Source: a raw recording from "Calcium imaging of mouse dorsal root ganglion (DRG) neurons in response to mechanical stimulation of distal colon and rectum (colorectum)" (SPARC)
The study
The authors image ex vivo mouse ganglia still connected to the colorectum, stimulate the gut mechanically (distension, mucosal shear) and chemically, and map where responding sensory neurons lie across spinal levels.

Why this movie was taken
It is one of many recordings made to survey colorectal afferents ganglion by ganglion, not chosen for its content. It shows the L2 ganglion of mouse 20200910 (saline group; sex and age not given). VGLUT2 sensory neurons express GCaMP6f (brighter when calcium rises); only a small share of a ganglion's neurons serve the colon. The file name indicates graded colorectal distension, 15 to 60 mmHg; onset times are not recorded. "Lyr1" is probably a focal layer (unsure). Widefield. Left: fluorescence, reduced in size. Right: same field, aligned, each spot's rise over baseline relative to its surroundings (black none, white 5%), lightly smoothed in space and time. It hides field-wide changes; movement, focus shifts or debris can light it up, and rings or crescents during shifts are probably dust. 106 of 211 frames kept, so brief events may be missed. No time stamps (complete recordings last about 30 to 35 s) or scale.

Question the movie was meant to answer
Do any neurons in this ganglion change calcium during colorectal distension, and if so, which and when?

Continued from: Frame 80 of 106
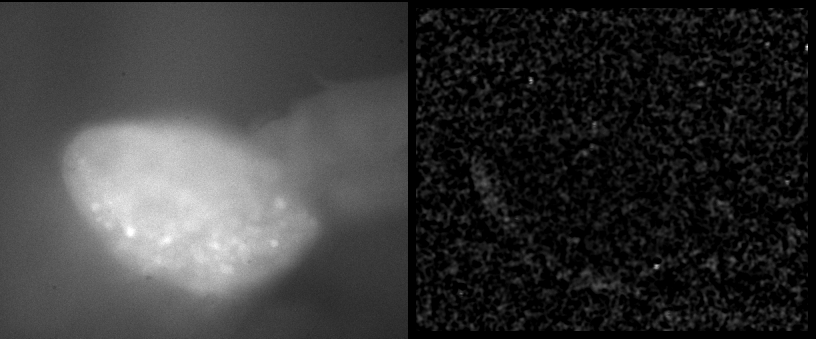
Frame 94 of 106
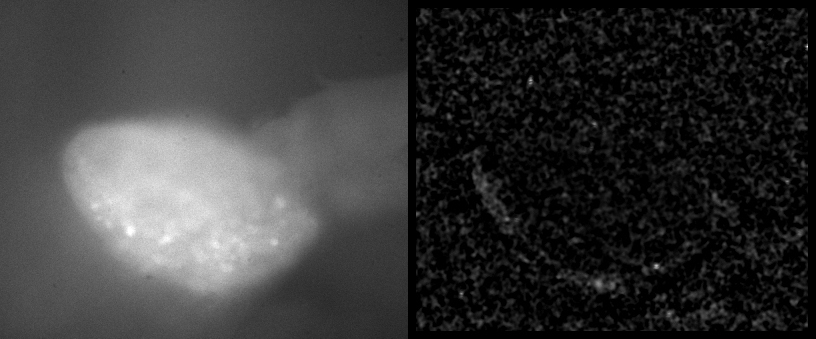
The ganglion creeps slowly back to its resting position, with no convincing afferent response. The free-margin band strengthens a little over the first few frames and then holds, while a thin line gradually extends from it along the lower edge and faintly up the trunk side. The dust signals change little, and the small remaining displacement fades to almost nothing by the current frame. Such creep over many frames fits viscoelastic relaxation of gut, nerve or connective tissue after the last and largest pull. No fifth displacement comes when the earlier rhythm would predict one. That supports a stimulus of four pressure steps and argues against a recurring cause such as perfusion pulsation.

The lower-edge patch lengthens along the margin, then develops a compact, roughly cell-sized core that stays put into the current frame. A slow, weak GCaMP6f rise in a marginal neuron is possible. However, no distinct soma is visible there, and the same place was as bright in the first frames of the movie, when the ganglion also lay at rest, so tissue position is the likelier cause. The faint patch at the ganglion's tip comes and goes near the flicker level.

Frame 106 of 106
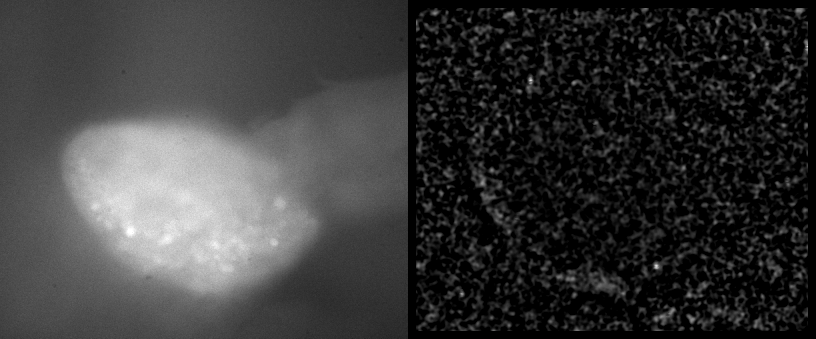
The ganglion ends the recording back at its starting position, with no convincing afferent response. The free-margin band and the dust signals change little, and the pattern is much the same as in the first frames, so the tissue has relaxed after the four displacements. The stronger grain in the final frame is probably a smoothing effect at the recording's end, not widespread firing.

The compact core at the lower edge, left open earlier, spreads into a streak along the margin that is wider than one soma, and its overall level hardly changes. A neuron clearing calcium should dim in place, so the edge at its resting position is likelier.

Across the movie, no visible soma shows a GCaMP6f rise that is cell-shaped and independent of movement, although the ganglion was probably displaced by all four pressure steps. A brief somatic rise of about 3% should have stood out from the flicker in the focused cells; rises of 2% or less could often be missed. That fits the small share of colonic neurons expected at L2, but does not prove silence, because weak, brief or out-of-focus responses could escape.

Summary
The L2 ganglion holds the cell bodies of sensory neurons whose peripheral branches can reach the colorectum. From other work, gut stretch opens mechanosensitive channels in their endings; spikes that invade the soma admit calcium, and GCaMP6f brightens.

Here the ganglion mainly moved, with no convincing neuronal response. It lay at rest in frames 1 to 4, was pulled sideways and held four times (about frames 6 to 18, 24 to 37, 43 to 55 and 61 to 74), and recoiled close to rest each time. Displacement grew from about half a soma width to roughly two-thirds, nearly one and just over one. The larger holds also turned the ganglion by up to about half a degree and changed its focus unevenly. After the last recoil it crept back to its starting position. If the recording lasted the usual 30 to 35 s, each hold took about 4 to 5 s. The bright somata stayed recognisable, and none showed a lasting rise independent of movement.

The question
The movie answers it in part. The four holds probably date the distension, as 15, 30, 45 and 60 mmHg in order: their number, rising size and duration match the four 5-s steps this group has described (PMC6513768), a second recording of this ganglion moves at the same frames, and no fifth hold follows. This is inferred from tissue movement, as pressure was not recorded.

I saw no neuron with a convincing calcium response during or after any hold. The best candidates failed: one flank soma brightened only at rest, another faded slowly through the movie, a lower-cluster soma brightened only while displaced and in better focus, and a lower-edge patch marked the resting position. A brief 3% rise in a focused soma should have been detected, and the same kind of measurement does find a changing soma in a T13 recording; rises of 2% or less could often be missed. Overall brightness fell smoothly by about 3%, probably bleaching, with no obvious step at the holds. So strong firing in focused cells is unlikely, but weak, brief or deep responses remain possible.

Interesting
1. Tissue movement appears to report the stimulus. Displacement grew with each step, and ganglia in two other mice also shifted in four steps during probable distension, while one recorded during mucosal shear did not. Tension carried from gut to nerve is the likeliest link; I am fairly sure of the timing, less of the path. Recording pressure in synchrony, then slackening the nerve, would test it.

2. The ganglion rotated, and its free end blurred while the lower cluster sharpened, so it probably tilted as well as slid. Somata therefore brightened or dimmed in step with distension without any spiking, a pattern easily mistaken for graded responses. I am confident of the rotation and uneven focus, but cannot tell tilt from true strain. Fast volumetric imaging with a calcium-insensitive marker, plus controlled nerve pulls, would separate these.

3. Bright somata cluster along the free and lower flank. In the other layer's recording more somata nearer the trunk are distinct, so focus explains part of this; neuronal type, GCaMP6f expression or resting calcium could explain the rest. Z-stacks, colonic retrograde tracing and high-potassium stimulation would help, and the last would also show whether these silent cells can respond.

